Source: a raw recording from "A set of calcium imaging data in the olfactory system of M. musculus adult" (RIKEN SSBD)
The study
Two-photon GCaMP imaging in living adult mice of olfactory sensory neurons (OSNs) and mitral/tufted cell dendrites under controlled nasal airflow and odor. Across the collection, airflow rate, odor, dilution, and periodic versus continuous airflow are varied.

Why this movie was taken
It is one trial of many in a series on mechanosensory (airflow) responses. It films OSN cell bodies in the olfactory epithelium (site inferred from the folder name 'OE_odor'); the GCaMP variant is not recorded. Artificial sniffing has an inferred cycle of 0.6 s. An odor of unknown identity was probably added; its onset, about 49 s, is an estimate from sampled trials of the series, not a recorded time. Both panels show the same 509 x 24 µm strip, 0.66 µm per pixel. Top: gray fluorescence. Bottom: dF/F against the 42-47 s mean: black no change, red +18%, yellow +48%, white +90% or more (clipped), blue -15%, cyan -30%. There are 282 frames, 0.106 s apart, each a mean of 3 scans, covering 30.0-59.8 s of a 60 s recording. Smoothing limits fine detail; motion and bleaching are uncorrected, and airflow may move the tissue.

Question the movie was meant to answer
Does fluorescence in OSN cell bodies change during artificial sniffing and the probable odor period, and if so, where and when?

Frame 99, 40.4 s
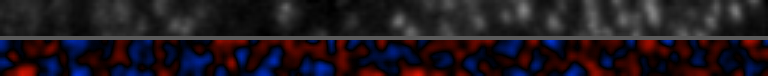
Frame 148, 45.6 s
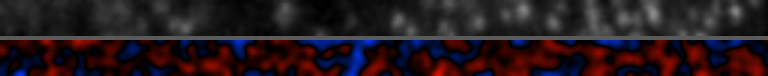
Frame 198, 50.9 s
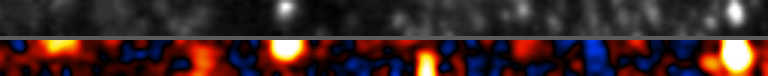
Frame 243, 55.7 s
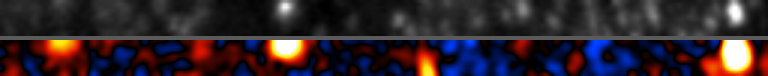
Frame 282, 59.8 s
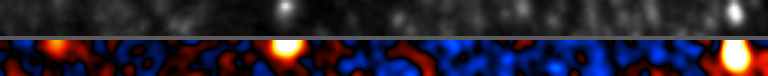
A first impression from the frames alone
Adjacent sensory neurons under the same odor have different response lifetimes. The neighbor starts with the others, peaks near 49.2-49.5 s and fades while the soma beside it is still rising and then holds a clipped gain to the end. Two cells this close probably receive similar odor, so a difference in receptor affinity, adaptation or calcium clearance is more likely than falling odor alone. Calcium feedback on the cAMP pathway is an established adaptation route. Depolarization block at high drive is another possibility. Indicator saturation could exaggerate the main soma's persistence.

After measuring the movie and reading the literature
Neighboring smell neurons answer one odor differently
Of eight clearly responding spots in a strip of a living mouse's nose, one smell-sensing nerve cell began to fade within about a second of the probable odor onset while a cell about 17 micrometres away kept rising for about two more seconds; both repeated this in a second recording, and earlier papers already describe such cell-to-cell differences.

Olfactory sensory neurons sit packed side by side, and neighbors usually carry different odorant receptors (established knowledge). The claim is that two close neurons start together under one odor but differ in how long they respond. Not testable here: receptor, odor concentration and spikes, hence the cause.

The timing difference is real for the one adjacent pair. An automatic census found the same eight clear responding sites in both movies; one of eight, the neighbor, peaks before 50 s, and the other seven peak at 51.2-52.0 s, in two of two movies. The neighbor and the bright soma 17 um away cross threshold in the same frame, 48.55 s. The neighbor reaches +74% at 49.5 s and then falls, while the bright soma's unsaturated edge climbs until 51.8 s. Between 49.6 and 51.5 s their slopes are opposite.

Image processing could mislead in three ways. Smoothing could leak bright light into the neighbor, but the mirror spot gets only a tenth of the neighbor's rise, and subtraction makes the neighbor briefer. The display clips the bright soma from 49.2 s, so its flat top is partly false; its edges fall by 18-40% depending on side, though all peak late. Averaging three scans blurs only about 0.1 s, far less than the two-second difference. Non-responding cells are flat, lateral shift is at most a quarter of a micrometre, and no frames are repeated. Raw data and axial shift could not be checked.

Some results go against the original wording. The neighbor is still at +23% at the end. Two other cells lose as much or more of their peak by then, so the early peak, not a uniquely short lifetime, sets it apart. The bright soma can be described as a leaky integral of the neighbor, which would let a falling drive plus slow calcium handling explain everything; but another cell as input fits equally well, so this favors no mechanism. Affinity, adaptation, clearance and local odor access remain untested. Depolarization block, published for neurons lacking OMP, has no direct support.

The second movie repeats the waveforms (correlation 0.99), but it is the same cells and apparently the same stimulus.

The nearest opened paper, Zak et al. 2020, already states that response kinetics across sensory neurons in one field are highly diverse and stable across trials; Zak 2022 describes it for 410 cells. What remains is one adjacent pair under artificial sniffing. The likely source, Iwata et al. 2017, could not be opened. I rate this a confirmed, repeatable but ordinary example of known diversity.

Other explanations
(1) Spillover makes the neighbor's signal. Against: mirror site has about a tenth of its rise and the main soma's slow shape; subtraction sharpens it. Under 0.02; it does add to the neighbor's late tail.

(2) Falling odor with identical cells. Against: opposite slopes; no scaled copy fits. Under 0.03. Falling drive COMBINED with different integration times stays open (fit non-specific).

(3) Different local odor access over 17 um (mucus, airflow). For: not measured. Against: same onset, and distant cells share the late peak (7 of 8 sites). About 0.1.

(4) Clipping or indicator saturation. Clipping contributes to the flat top, but all four unclipped flanks still peak at 51.6-53.5 s. GCaMP saturation could prolong the main soma; it cannot make the unsaturated neighbor fall. About 0.4 as contributor, under 0.05 as sole cause.

(5) Two overlapping cells in the main blob. For: flank decay differs by side (end/peak 0.60-0.82). It would not remove the difference, as all sides peak late. About 0.2 as a contributor.

(6) Depolarization block in the neighbor. For: such silencing is published for OMP-knockout neurons. Against: nothing here points to it; calcium alone cannot show it. About 0.05.

(7) Motion, focus or bleaching. Against: flat non-responders, shift at most 0.25 um; axial shift was not measured directly. About 0.02.

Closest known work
Nearest: PMC7335155 (Zak et al. 2020 Nat Commun; opened). Two-photon imaging of OSN somata in the mouse epithelium in vivo: 'calcium response kinetics across all OSNs in a field of view are highly diverse', and the waveform of individual cells is 'remarkably stable across trials of the same odor when respiration is stabilized' (their Supplementary Fig. 1, not viewable here). Same: tissue, method, diversity within a field, repeatability. Differs: freely breathing, not artificial sniffing; no named adjacent pair or spillover test in the passages read. What is left as new: only this one adjacent pair under artificial sniffing.

PMC9354957 (Zak 2022; opened): 410 OSNs in one field under a 60 s odor; waveform and latency vary from cell to cell, sorted by time to peak (Fig 3D-E, caption only); suggests multiple OSN subtypes and names receptor adaptation and calcium handling.

PMC7198493 (Nakashima et al. 2020; opened): OMP buffers cAMP and prevents depolarization silencing; mechanism only.

Not opened: PMC8260259 (Inagaki 2021, not in the open collection); Inagaki 2020 and Iwata 2017 (reference lists only).

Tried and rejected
Spillover as cause: rejected by mirror and maximum-late-trace subtraction. Clipping: accounts for part of the plateau, not the timing. Motion: rejected as cause. Splices, repeated frames: none found. Duplicate of movie 45: rejected. Neighbor as scaled copy of another cell: rejected. Main soma as an integral of specifically the neighbor: rejected as non-specific. Sniff-band amplitude: a 1.65 Hz peak before odor in all three cells, small in the neighbor and confounded by possible motion; not used. A check stopped on an error and was rerun as a check.

